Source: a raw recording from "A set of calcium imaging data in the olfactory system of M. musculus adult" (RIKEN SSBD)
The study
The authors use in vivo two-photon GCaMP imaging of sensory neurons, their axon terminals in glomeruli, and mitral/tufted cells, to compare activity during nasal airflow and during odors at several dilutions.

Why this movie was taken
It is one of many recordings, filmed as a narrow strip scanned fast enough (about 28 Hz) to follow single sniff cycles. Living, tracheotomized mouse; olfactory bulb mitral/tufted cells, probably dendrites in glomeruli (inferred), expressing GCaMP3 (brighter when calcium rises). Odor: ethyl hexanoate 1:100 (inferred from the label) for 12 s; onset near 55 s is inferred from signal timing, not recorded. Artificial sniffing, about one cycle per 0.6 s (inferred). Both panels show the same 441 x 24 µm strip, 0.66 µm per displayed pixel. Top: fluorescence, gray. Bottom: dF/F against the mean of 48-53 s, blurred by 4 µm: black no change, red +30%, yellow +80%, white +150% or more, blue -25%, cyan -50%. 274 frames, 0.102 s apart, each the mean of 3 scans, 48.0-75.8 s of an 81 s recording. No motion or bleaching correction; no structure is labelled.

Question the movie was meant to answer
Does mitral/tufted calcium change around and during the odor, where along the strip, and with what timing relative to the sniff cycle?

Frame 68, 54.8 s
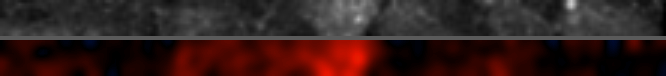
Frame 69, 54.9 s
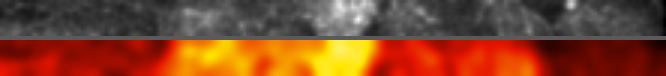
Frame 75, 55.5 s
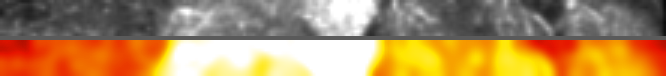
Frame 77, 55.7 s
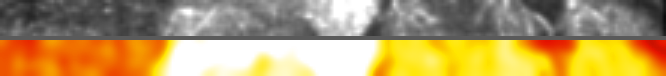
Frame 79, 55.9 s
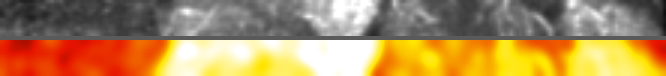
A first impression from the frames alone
One glomerular zone is excited late, goes silent while the odor probably continues, then becomes active again about 2 s after the presumed odor end. Seen: calcium lags the other zones at onset and peaks near 56.7 s. It is at baseline by about 62 s, stays slightly below baseline until about 69 s, then returns to about +25-40% with the same process reappearing in place. Over the same seconds the zone before the spot and the mid-strip tuft's strong neighbor lose their signal. Inference: this double activation could be a bell-shaped concentration response, in which a high odor level silences the sensory axons (depolarization block) or recruits dominant inhibition, and the falling level passes back through the effective range. A true off-response (rebound after inhibition) is an alternative. Bleaching or focus loss is unlikely because the signal returns in place while adjacent zones move the other way.

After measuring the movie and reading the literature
Smell-brain zone falls silent, then reactivates after odor
In 4 of 4 recordings of one small zone in one mouse's olfactory bulb, activity first surged with a concentrated odor, then faded and lost its normal sniff-by-sniff pulsing while the odor probably continued, and about two seconds after the probable odor end started pulsing again, more strongly than before; the cause is untested.

The decisive tests of cause could not be run: there is no concentration trace, dilution series, blank trial or sensory-axon recording for this field. The one test of mechanism available, sniff phase, came out mixed.

What is seen is firm but narrow: one glomerular zone in one mouse, in 4 of 4 trials. Its mitral/tufted dendrites are excited by ethyl hexanoate one sniff (0.6 s) later than zones B-D, peak near 57 s, and return to baseline by about 62-63 s. Between 65 and 68.5 s they lie 5-16% below baseline. From 68.3-68.8 s they become active again, reaching +45 to +53% at 72-76 s. The quiet period is a loss of drive: the sniff-locked rhythm falls from 8.5% in clean air to 1.8%, then returns at 14.0%. Zones A, B and D keep pulsing until the probable odor end near 67 s. The same structure carries the first peak and the return, with map correlations of 0.90-0.93 in all four trials.

Three-scan averaging, 4 um smoothing and excerpting of the recording cannot easily make this, because other zones treated the same way do not show it. The 0.1 s frames resolve the 0.6 s cycle. Frame registration and neighbor subtraction keep it in 4 of 4 trials. A 3 px shift alters the zone by at most about 3%, so only the small dip of trial 12 is marginal. Gamma inversion with unknown black level makes percentages approximate. Excerpting hides what follows 75.8 s.

I favor, at 0.55, odor-driven shut-off followed by re-excitation from lingering odor. Zone A's persistent response supports lingering odor. Published input recordings show strong adaptation at high concentration and suppression mirrored in input.

Evidence against: the zone responds late, not like a most sensitive glomerulus. The earliest, strongest zone C falls silent without overshoot. The returning pulses align with those of B and C, nearly as in clean air, although against A they look odor-like. The absolute phase shift depends on an unrecorded sniff clock. Changed airflow drive therefore stays at 0.22. Lateral inhibition lacks tight timing: D's fall precedes E's rise in 3 of 4 trials and follows it in one. Rebound remains at 0.15.

The reader's observation is confirmed; whether the bell-shaped interpretation is right cannot be told. The nearest paper opened, PMC13066794, reports post-odor activity and rebound in mitral/tufted glomeruli. What is left as new is the excitation-silence-excitation sequence of one zone with its sniff rhythm lost and regained. The probable source paper could not be read and may already plot it.

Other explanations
1. Release of slow lateral inhibition (0.22, within the family above). For: E returns during the decline of B and D. Against: E was strongly excited while they peaked; steepest post-odor fall of D precedes E's steepest rise in 3 of 4 trials by 0.7-1.5 s but follows it in trial 11, so there is no tight coupling.
2. Changed or enhanced airflow (mechanosensory) drive after odor (0.22). For: E, B and C pulse together after odor in 4 of 4 trials (E minus B and E minus C within 20 deg at 71-75.8 s), close to their clean-air relation. Against: E's tonic level is about +50% and its rhythm is larger than in clean air, while B's and C's rhythms are not; A keeps roughly its odor phase.
3. Pure rebound or off-response (0.15). For: published off-responses. Against: ramps over about 3 s, lasts at least 6 s and is sniff-locked.
4. Return timed from odor onset (0.04). Not separable: durations equal, onsets differ by 0.2 s.
5. Second odor pulse, drift, focus or bleaching (0.04). B and D show no new rise; registered and surround-subtracted signals keep the effect.

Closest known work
Nearest opened: PMC13066794 (passages), mouse mitral/tufted glomerular dendrites with post-odor activity anticorrelated with odor activity, including rebound after suppression. Same: post-odor activation of glomeruli. Left as new: one zone excited, silenced, then excited again in each of 4 trials, with its sniff rhythm measured under artificial sniffing before, during and after.
Others opened: PMC8059884, strong adaptation at high concentration, suppression mirrored in glutamate input; no such late return in the passages read. PMC11908152, rise-then-fall concentration responses of mitral/tufted glomeruli attributed to lateral inhibition; across dilutions, not within a trial. PMC3578271, juxtaglomerular off-responses proven offset-locked by varying duration. PMC4219419, occasional mitral off-responses, none in almost 1000 tufted cell-odor pairs. PMC8474650, mitral/tufted output adapts more than input. PMC4672005, cites strong receptor-neuron adaptation at high concentration. PMC3610170, apparent offset responses from sniff changes, which artificial sniffing should limit. PMC6597857, PMC12236928, PMC7335155: nothing closer in the passages read.

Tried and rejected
My own earlier claim that the return has the odor phase rather than the airflow phase is withdrawn. Its size depends on the assumed sniff frequency: 44 to 223 deg for 1.652-1.672 Hz, because no sniff trace exists. Clock-free comparison gives a shift of about 165-195 deg against A, but only about 12-40 deg against B, 13-30 deg against C, and -25 to -50 deg against D. That a nonzero shift holds at every frequency tried does not say whether E or the sniff reference changed.
Also rejected: drift, focus, saturation, repeated frames and bleaching as the cause; neuropil spread from the adjacent strip. Onset- versus offset-locking by trial jitter was not possible. The bright spot is not an independent reference, since its trace follows E.

